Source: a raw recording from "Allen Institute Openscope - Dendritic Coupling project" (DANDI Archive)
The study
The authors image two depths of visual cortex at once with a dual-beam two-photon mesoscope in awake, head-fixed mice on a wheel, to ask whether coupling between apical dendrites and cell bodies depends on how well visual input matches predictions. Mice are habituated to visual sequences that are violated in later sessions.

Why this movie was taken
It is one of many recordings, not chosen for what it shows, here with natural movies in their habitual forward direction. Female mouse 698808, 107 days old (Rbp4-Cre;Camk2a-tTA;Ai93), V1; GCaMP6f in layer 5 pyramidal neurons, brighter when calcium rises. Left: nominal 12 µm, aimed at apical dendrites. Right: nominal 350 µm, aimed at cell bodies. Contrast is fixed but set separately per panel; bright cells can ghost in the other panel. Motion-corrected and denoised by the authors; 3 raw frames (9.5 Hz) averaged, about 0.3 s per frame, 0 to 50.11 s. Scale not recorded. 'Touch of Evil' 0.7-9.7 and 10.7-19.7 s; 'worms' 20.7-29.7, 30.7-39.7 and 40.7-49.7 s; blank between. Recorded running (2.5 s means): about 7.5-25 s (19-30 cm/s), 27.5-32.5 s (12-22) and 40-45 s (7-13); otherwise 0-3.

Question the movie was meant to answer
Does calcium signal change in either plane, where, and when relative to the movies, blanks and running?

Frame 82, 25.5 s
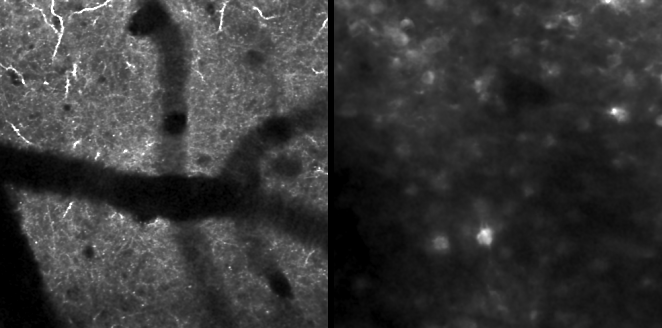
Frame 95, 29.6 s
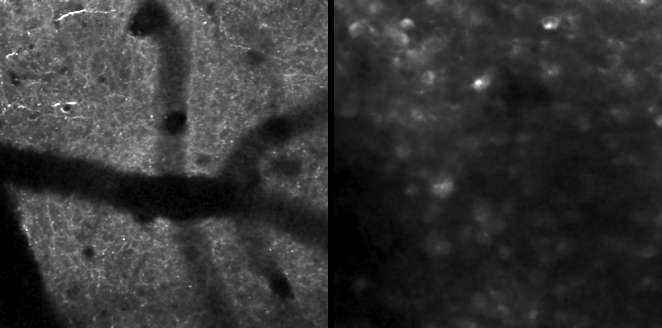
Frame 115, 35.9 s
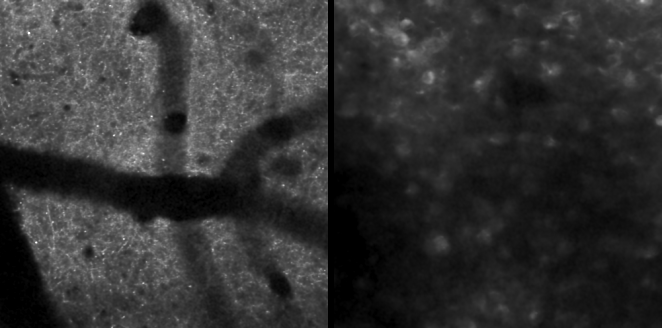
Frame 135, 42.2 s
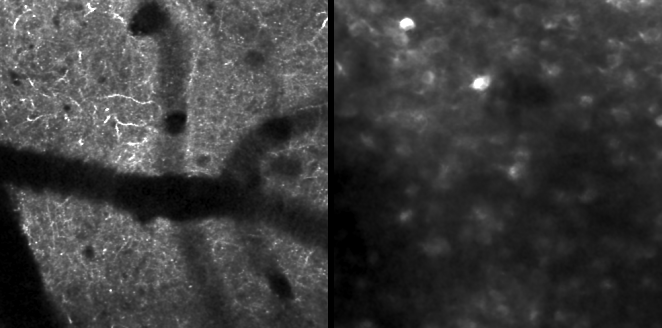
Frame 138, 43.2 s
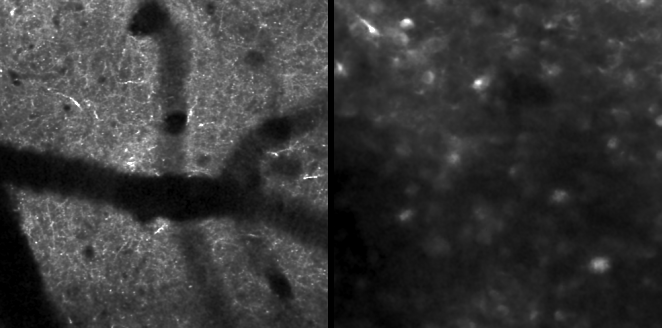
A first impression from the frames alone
One layer 5 soma appears to be active in the same part of all three worms showings, at rest and near running. Seen: a soma at what looks like the same place is lit at 24.3-28.4, 34.4-35.9 and 44.8-46.6 s, starting about 3.3-4.1 s into each showing. The second showing at this point is at rest, while the first and third fall in or near running. Onsets are coarse because only selected frames are shown. Inference: this is a better candidate for scene-locked somatic drive than the edge-group cell in the notes, because it responds across running states. Caution: a soma at or very near the same place is also lit at 18.6-19.9 s, in the other clip, so it is not exclusive to worms.

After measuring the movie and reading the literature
Deep cell flashes at same film moment, thrice
In one mouse, a deep visual-cortex cell lit up about 3.4 to 3.9 seconds into 3 of 3 showings of one film clip and 0 of 2 of another, once while the mouse stood still, and the flash in the other film that seemed to spoil this pattern came from a second source overlapping it.

The tests that would prove scene drive, many repeats with eye and pupil data, cannot be run on this 50 s excerpt. Two results also limit it: an A-like cell is active in reversed Touch of Evil on day 120, and the field as a whole shows some locking across different clips.

The first reader saw one deep cell lit at the same part of all three 'worms' showings, and worried that it also lit in 'Touch of Evil'. The pixels show why: two sources overlap. In worms the light first comes from a round body near (107,241.5). In the Touch of Evil event, and again at about 27 s, it comes from a body 5-6 pixels lower with a process to the upper left. Each shape returns almost unchanged (0.97-0.98 within A, 0.97 within B, 0.56-0.59 between), while frames move by at most 0.1 pixel. Fitted together, A is active in 3 of 3 worms and 0 of 2 Touch of Evil showings, with half-maximum onsets at 3.37, 3.41 and 3.92 s; at quarter-maximum the spread widens to 0.89 s. B explains the contradicting event and the tail of the long first event. A's purest pixels still carry spill from B.

Is A driven by the scene? Probably, but from three trials and a hand-picked cell. Its locking has family-wise p = 0.031 on two region sets, and vanishes in every combination with Touch of Evil. One response of three is at recorded speed zero. Running stops near all three, but A starts before one stop and at least 1.6 s after another. Nine of 109 regions lock to worms, against a null mean of 0.7, yet mixed clips give 2-5, so elapsed time or state contributes in the field.

Could processing have made this? The display averages three raw frames and the authors denoised the data. Both can smear onset by a fraction of a second; neither is likely to create two distinct recurring shapes (inference). The panel shrink and out-of-focus light may exaggerate the overlap. The excerpt is the larger risk: it holds only three worms showings in a row.

On day 87 events cannot be assigned to A either way. No other movie replicates the finding.

The nearest known result is that mouse V1 cells fire in fixed movie segments, including during immobility; sparse timed episodes and contamination by neighbours are also known. No paper on this dataset was found. What remains is a correction: two overlapping sources, differently timed, that one mask would merge.

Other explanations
Probabilities refer to the main cause of A's 3/3 pattern; with 0.7 for scene drive they sum to about 1.
1. One cell active in both clips on this day: footprint says no; 0.03.
2. Chance coincidence of sparse events: P(span at most 0.9 s) 0.024 for a single pre-chosen cell, family-wise 0.031; the cell was hand-picked and there are three trials; 0.12.
3. Running offset or arousal change: running stops near 25, 32.5 and 45 s. A starts before the stop in worms 1 (24.1 s, in a 25 cm/s bin) and at least 1.6 s after it in worms 2 (34.1 s). Only 2.5 s bins, no pupil; 0.08.
4. Fixed 10 s rhythm, time since clip onset, or eye movement rather than content: mixed-clip triples show some locking in other ROIs, which favours this for the population; A itself shows none with Touch of Evil; 0.05.
5. Neuropil, crosstalk ghost, field-wide surge: r -0.07 with plane mean, 0.06 with upper spot; 0.01.
6. Motion or saturation: at most 0.1 px, no saturation; 0.01.

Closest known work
Nearest: PMC10619982 (opened, passages). Mouse V1 cells fire in fixed 'movie-fields' (97.3% tuned) and 94.7% remain tuned in immobile data. Same: firing locked to a movie segment, surviving rest. Differs: Neuropixels spikes, another clip, passages read not split to Rbp4 layer 5. What is left as new: only this one layer 5 cell and the separation from its overlapping neighbour.
PMC8397750 (opened, passages): two-photon V1 responses to Touch of Evil are sparse, time-precise episodes with changing gain over weeks.
PMC8815790 (opened, passages): neighbouring sources cause false transients; unmix by footprint. Same hazard as B in A's mask.
PMC6071196 (opened, passages): decoding of stimulus class in Allen populations including Rbp4; not single-cell locking.
PMC13082715 (opened, passages): running can change tuning as well as gain in mouse visual cortex.
PMC6974354 (abstract only): layer 5 soma-tuft coupling independent of stimulation and locomotion.

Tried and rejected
Single-mask trace: mixes A and B (312 in the Touch of Evil event, 130-154 in the A windows).
Worms-only across days: contradicted by day 120.
Day 87 as a repeat, or as a counterexample: both dropped, since assignment depends on the registration.
Clip-specific locking of the whole population: dropped. Mixed-clip triples also exceed the null, and same-clip versus cross-clip correlations were mixed. Worms 1 vs 3 in main was 0.300 against null maximum 0.273, but worms 1 vs 2 (0.115 vs 95% 0.121), worms 2 vs 3 (0.176 vs 0.245) and Touch of Evil (0.094 vs 0.110) did not exceed it. Worms in rec_15984480 was 0.076 vs 0.072; in rec_15983509 worms was 0.023 vs 0.022 while cross-clip pairs reached 0.115.
Motion, saturation, crosstalk, plane mean.

